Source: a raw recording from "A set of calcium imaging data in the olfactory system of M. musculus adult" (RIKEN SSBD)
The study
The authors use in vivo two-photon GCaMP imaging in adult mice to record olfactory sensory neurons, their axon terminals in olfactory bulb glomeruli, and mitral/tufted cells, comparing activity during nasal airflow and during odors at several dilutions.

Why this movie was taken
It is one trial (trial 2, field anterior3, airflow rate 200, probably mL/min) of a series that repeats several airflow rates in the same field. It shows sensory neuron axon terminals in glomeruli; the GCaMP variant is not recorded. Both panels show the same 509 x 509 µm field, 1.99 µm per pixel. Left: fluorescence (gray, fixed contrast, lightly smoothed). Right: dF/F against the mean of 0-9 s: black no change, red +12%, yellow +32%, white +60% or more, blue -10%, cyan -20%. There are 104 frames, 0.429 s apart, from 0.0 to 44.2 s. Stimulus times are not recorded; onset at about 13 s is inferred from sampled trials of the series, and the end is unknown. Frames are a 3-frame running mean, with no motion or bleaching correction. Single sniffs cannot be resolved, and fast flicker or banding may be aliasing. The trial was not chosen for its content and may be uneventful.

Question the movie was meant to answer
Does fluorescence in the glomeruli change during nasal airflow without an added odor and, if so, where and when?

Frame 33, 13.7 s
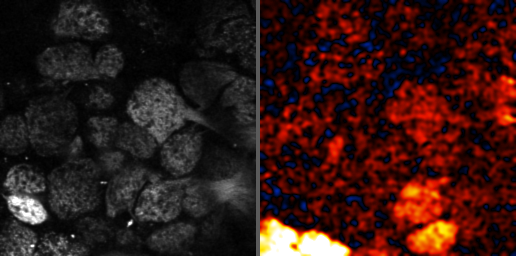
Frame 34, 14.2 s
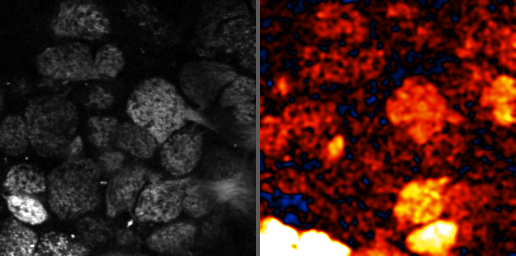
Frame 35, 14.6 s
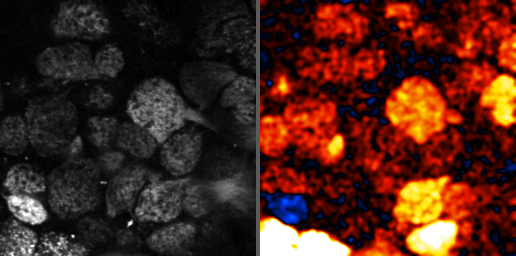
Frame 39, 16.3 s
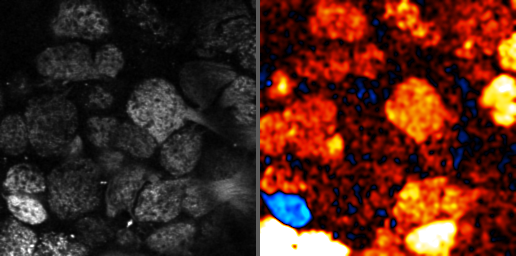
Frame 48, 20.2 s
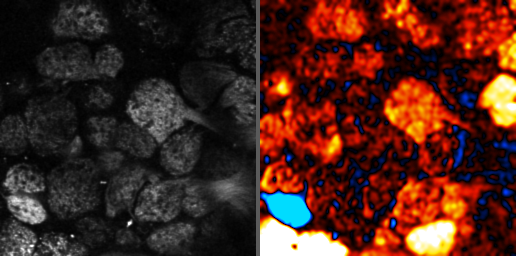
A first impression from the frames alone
The glomerulus with the brightest resting signal is the only one clearly suppressed during airflow, possibly because the air washes away a tonic odor. Seen: this glomerulus starts to dip at about 14.2 s, and the dip fills its outline by 14.6 s. It passes the display floor by about 18-19 s, reaches about -32% in raw fluorescence at 24.0 s, and its interior is back near baseline by about 31.8 s. Its borders and mottling stay sharp, and the gray panel dims too. Established: sensory neurons can fire spontaneously, and their terminals are inhibited by GABA and dopamine. Inference: a very bright rest state could mean tonically active axons. Besides an inhibitory odorant or presynaptic inhibition, cleaner supplied air may dilute an odorant the mouse normally breathes (cage, rig or its own odor), so removing a stimulus would look like suppression. The notes did not consider this. High indicator content without tonic firing is still possible.

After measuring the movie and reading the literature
Air through the nose dims the brightest glomerulus
When air with no added odor flows through a mouse's nose, one cluster of smell-nerve endings that is unusually bright at rest dims in all six recordings checked, by about a fifth at slow flow and 30 to 41 percent at faster flow, for reasons that remain untested.

First, what is missing: no filtered-air, drug, cell-body, calcium-insensitive or no-flow test exists here, so the cause of the effect, including the reader's odor washout, is untested. What follows concerns one glomerulus in one field, probably one mouse.

In this field most glomeruli brighten or hardly change when air flows through the nose. One does the reverse in 6 of 6 trials. It rests more than three times brighter than any other glomerulus measured in the main trial. There it begins to fall about a second after its neighbors rise, loses about a third of its fluorescence by 23.6 s and is back by 32-36 s. No random window in any movie falls as far (0 of 2000 each). Texture stays sharp, drift is at most half a pixel, and clipping only makes the dip look smaller. The dip lasts 10 s in the fluorescence panel, so averaging, blur or dF/F display cannot have made it. After subtracting control areas it is -20 and -21% at rate 50, -31 to -34% in three trials at 200 and -41% in one at 300. The difference between 50 and the higher rates is consistent; 300 rests on one trial.

The claim that it is the only suppressed glomerulus holds in the main trial but fails in both rate-50 trials. There a second glomerulus falls 11-16%, when it rested 40-70% brighter than in the four trials where it was excited. Suppression may need raised resting activity, but rate and resting level change together (inference).

At rate 50 most excitation is brief, yet the dip holds until flow ends. The strongly active lower-left pair predicts a dip that shrinks from -19 to -12% and -20 to -14%; the observed dip held or deepened in 2 of 2. This favors a cause that follows the flow over inhibition by that pair. Against my reading, a single-gain model favors the pair (R2 0.90 against 0.83), its onset comes first, and the step window was set from the data. Inhibition by neighbors stays at about 35%. A loss of up to 35-44% suggests much of the resting brightness depends on calcium (inference).

The record does not mention suppression, and the probable source, Iwata et al. 2017, could not be read. The nearest paper opened, PMC6768483, reports mild average suppression of dorsal sensory input by pressure change; PMC13116878 reports uneven basal activity with little effect of clean air. What is left as new is one very bright input glomerulus, repeatably suppressed by plain airflow: a new case of a known kind.

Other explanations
1. Presynaptic (GABA-B/D2) inhibition driven by active neighbors, about 35%. For: dip onset (13.7-14.6 s) follows the lower-left pair (13.3 s) in 6 of 6 movies; that pair, low-pass filtered, predicts the dip with nearly one gain across rates (-0.17 to -0.18, R2 0.90). Against: in 2 of 2 rate-50 movies its best fit predicts the dip shrinking between 18 and 23.2 s (-19 to -12%; -20 to -14%) while the dip held or deepened, and it predicts too little recovery in 50_2 by 26.5 s (-9.4% against -4.2% observed; 50_4 -10.7 against -8.5%). Summed field activity fits poorly jointly (R2 0.63; 0.40 without the pair). PMC7335155 describes GABA-B reduction as largely intraglomerular. Sources outside the field, unseen interneurons or slow inhibition are not excluded.
2. Intracellular pH change affecting GCaMP: about 5%, untested.
3. Motion, focus, bleaching, hemodynamic shading: under 5% for this dip (outlined by one glomerulus, 6 of 6). They may explain the diffuse fall in 200_4.
4. Display, projection or averaging artefact: under 2%. The dip is in the fluorescence panel, not only dF/F. The 3-frame mean (1.3 s) and 4 um dF/F blur can smear onset and edges but cannot create a 10 s dip. Clipping makes the dip look smaller. The rendered 8-bit movie, not the raw file, was measured; offset and display scaling make percentages approximate.
5. High indicator amount alone: gives brightness, not a dip.

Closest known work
Nearest opened: PMC6768483 (passages read): OMP-GCaMP6f input imaging with clean-air flow and vacuum; the dorsal bulb shows mild average response suppression to pressure change. Same: OSN input decrease without odor. Differs: widefield, z-scored averages, no single bright glomerulus.
PMC13116878 (passages read): stable differences in resting glomerular calcium, driven partly by endogenous and airflow-evoked OSN firing, little by ambient odor; decreases from a high basal level proposed as a signal. Differs: no significant group change in clean air (some glomeruli rose or fell slightly across the manipulations).
PMC7335155 (passages read): inhibitory responses seen more easily in OSN glomeruli than cell bodies. Differs: odor. It cites Inagaki et al. 2020 and Pfister et al. 2020 on OSN inhibition (neither opened).
PMC3578271 (passages read): in 2013, inhibited signals were said never to have been seen in receptor terminals.
PMC5676773 (abstract only): fly inhibitory odors reduce constitutive receptor activity. Differs: fly, odor.
PMC12506969 (passages read): airflow discrimination through the bulb; nothing found on terminal suppression.
PMC6596515 and PMC7443284: not in the open collection.
Left as new: one identified, brightest-at-rest input glomerulus that falls by 19-41% in 6 of 6 plain-airflow trials.

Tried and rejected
- Clipping, drift, defocus and field-wide dimming as causes of this dip: rejected, though 200_4 contains a diffuse component of about -8%.
- Chance or patchy dimming: 0 of 2000 random windows in each of 6 movies fall as far.
- Summed neighbor excitation as the driver: poor joint fit, though good in 200_3 and 300_3 alone.
- The lower-left pair as the driver: wrong time course in 2 of 2 rate-50 movies, not excluded.
- 'Only one suppressed glomerulus' as a general rule: rejected at rate 50.
- Comparison of exponential decay constants between glomeruli: unstable fits, not relied on.
- All ten literature searches found no matching case; keyword search of open papers only.

